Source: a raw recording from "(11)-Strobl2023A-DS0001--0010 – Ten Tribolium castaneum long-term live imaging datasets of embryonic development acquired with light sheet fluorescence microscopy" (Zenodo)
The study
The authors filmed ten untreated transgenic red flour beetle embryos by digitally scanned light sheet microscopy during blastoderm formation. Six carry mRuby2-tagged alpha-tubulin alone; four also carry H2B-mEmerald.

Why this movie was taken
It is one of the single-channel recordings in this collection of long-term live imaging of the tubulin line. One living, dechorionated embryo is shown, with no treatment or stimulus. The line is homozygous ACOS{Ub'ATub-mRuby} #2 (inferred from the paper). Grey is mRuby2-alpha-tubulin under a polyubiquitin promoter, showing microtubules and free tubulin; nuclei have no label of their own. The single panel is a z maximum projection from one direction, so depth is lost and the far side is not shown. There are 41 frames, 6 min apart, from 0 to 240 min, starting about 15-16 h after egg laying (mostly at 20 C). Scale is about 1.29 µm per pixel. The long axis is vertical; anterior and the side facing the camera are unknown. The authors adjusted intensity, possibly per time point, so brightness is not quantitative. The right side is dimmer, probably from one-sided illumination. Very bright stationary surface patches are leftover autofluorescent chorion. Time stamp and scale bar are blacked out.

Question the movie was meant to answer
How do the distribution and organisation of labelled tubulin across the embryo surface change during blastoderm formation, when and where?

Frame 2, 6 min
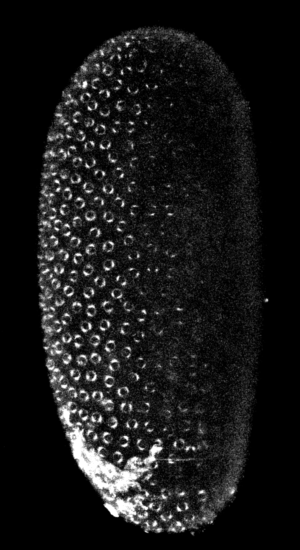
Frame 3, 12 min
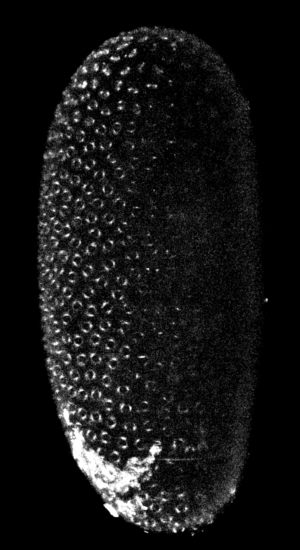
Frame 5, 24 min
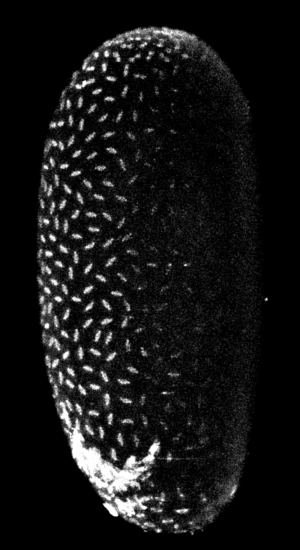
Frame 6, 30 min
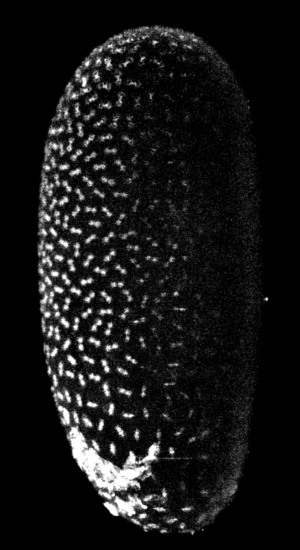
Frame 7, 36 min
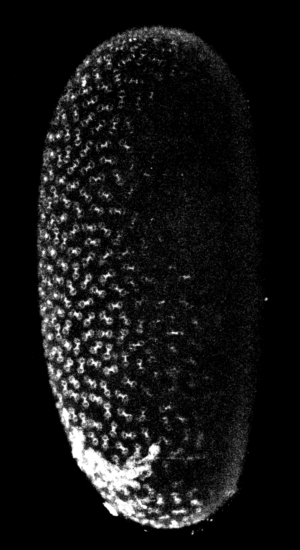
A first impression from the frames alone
Spindles shift together toward the leading pole during mitosis. Several recognisable energids near the remnant hold their position from 0 to 12 min. They then move toward the pole where mitosis starts. The largest step is 24 to 30 min, by eye about 10 µm using the ~15 µm spindles as a ruler, and the spindles I matched move by similar amounts. The chorion remnant and the embryo margin do not move, so stage drift is unlikely. At 36 min some figures appear to have stopped or moved slightly back. This is a collective displacement at metaphase-anaphase, opposite to the direction of the wave, and the notes do not describe it. Nuclear displacement linked to mitosis is known in fly syncytia. Here it may reflect the leading region shortening or relaxing after anaphase, the remnant-side spindles pushing, or a yolk or cortex contraction.

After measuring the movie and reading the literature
Beetle egg nuclei swing together during division
While nuclei divide in a wave along a living flour beetle egg, the visible sheet of nuclei slides along the egg's long axis, near one end about 13 µm in six minutes towards the end that divides first and then about 28 µm back, before swinging again and settling.

What could not be tested comes first: with one tubulin channel, a projection and 6-min frames, the force behind the movement is unknown. The tested rule that spindles always move towards the leading pole at metaphase failed.

The movement itself is real. In this flour beetle egg the nuclei lie at the surface in shared cytoplasm and divide in a wave starting at the top. Between 24 and 30 min, 19 of 20 spindles near the chorion remnant move 10.1 ± 1.0 px (13 µm) towards that pole, and spindle angles agree only at that shift. A mirrored target matches far worse. The remnant and left margin stay within about 1 px, and spindles barely move from 0 to 12 min.

The first reader missed the largest part. From 30 to 36 min the sheet moves about 22 px (28 µm) back, with 13 of 20 matched near the remnant and 15 of 19 just above. This exceeds a nuclear spacing, so it is easily mistaken by eye. A second forward swing from 36 to 48 min is given by two methods, with modest margins, and fails spot matching near the leading pole. The sheet then relaxes by about 66 min.

It is not local to the remnant: the forward stroke occurs first near the leading pole and reaches the remnant one frame later, when the top is already returning.

All 8 divisions in the 4 embryos examined contain collective steps of at least 4 px, and mirrored controls were accepted 0 of 128 times. Direction varies. The next division in this embryo starts the opposite way. In DS0005 the nuclei first move partly towards the leader, then away in 7 of 7 bands, and they keep moving into interphase. DS0005 is also the least well matched.

A maximum projection could distort sizes near the curved poles, but it cannot make flank spindles slide out and back inside a fixed outline.

The best explanation, as a class, is collective displacement of a connected nuclear layer while neighbouring regions are in different mitotic phases. Spindle pushing, actin changes and yolk or cortex contraction all remain untested.

The passages read of the source paper do not report it. The nearest paper opened, on the fly, describes a long-axis 'breathing mode' that follows the mitotic wavefront. What is left as new is the beetle and possibly the repeated swing. A fly 'yo-yo' paper and a Tribolium paper could not be opened, so this is scored as a new case of a known kind.

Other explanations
1. Stage drift or rolling: remnant and left margin fixed to about 1 px; top and bottom move oppositely at 24>30 min. <3%.
2. Wrong matches across the nuclear lattice: excluded for 24>30 min in the named area (19/20; mirrored 0.25). About 3% for that step, about 5% for the 28 µm return, about 15% for the second swing.
3. Frames out of order: stages advance in order. <2%.
4. Remnant pushing or local damage: the same step occurs first at the far pole, and embryos with little chorion also move. About 5%.
5. Projection: a maximum projection can hide depth change and shorten distances where the egg curves, but cannot make flank spindles slide 28 µm and return inside a fixed outline. About 3% as the sole cause; it could distort sizes near the poles.
6. Leading region shortening after anaphase: fits convergence at 24>30 min, not the forward step at the top itself nor the second swing. Partial contributor about 30%.
7. Yolk or cortex contraction carrying the nuclei: untested, about 35% as main driver.
8. Mutual pushing by spindles and asters: untested, about 35%.
Items 6-8 can act together.

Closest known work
PMC3813724 (Idema 2013, Drosophila; opened), nearest opened: nuclei move collectively, almost only along the long axis, after metaphase and anaphase onset, following the wavefront as a 'breathing mode', neighbours hardly moving relative to each other. Same in kind. Left as new: the beetle, the size of the swing (28 µm in 6 min), and the probable second swing; the fly account describes moves to new equilibrium positions.

Lv 2020, fly 'Yo-yo movement of nuclei': not opened and not found; seen only as reference 26 of PMC9259616. By title it may already cover back-and-forth movement.

PMC9259616 (cricket; opened in passages): nuclear movement there is unsynchronised and not carried by flow. Differs.

PMC10645513 (fly cortex-driven flows; not opened): bears on the contraction rival.

PMC3930475 (Benton 2013, Tribolium): could not be opened, so an earlier Tribolium report is not excluded.

PMC6047830, PMC12705995 (Tribolium; not opened): titles and abstract openings concern morphogenesis or datasets.

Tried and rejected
- Patch searches of ±9 and ±18 px hit their limits; widened to ±28 and ±45 px for siblings. Even so, several DS0005 steps stayed unmatched or at the limit.
- Automatic staging by core/ring ratio did not separate stages; stages are by eye.
- The right-edge speck was unusable as a fiducial.
- A map figure gave no output, replaced by checks.
- A fixed 'towards the leading pole' rule was looked for and not found.
- 'Confined to mitosis' from the first draft was dropped, because DS0005 keeps moving into interphase.

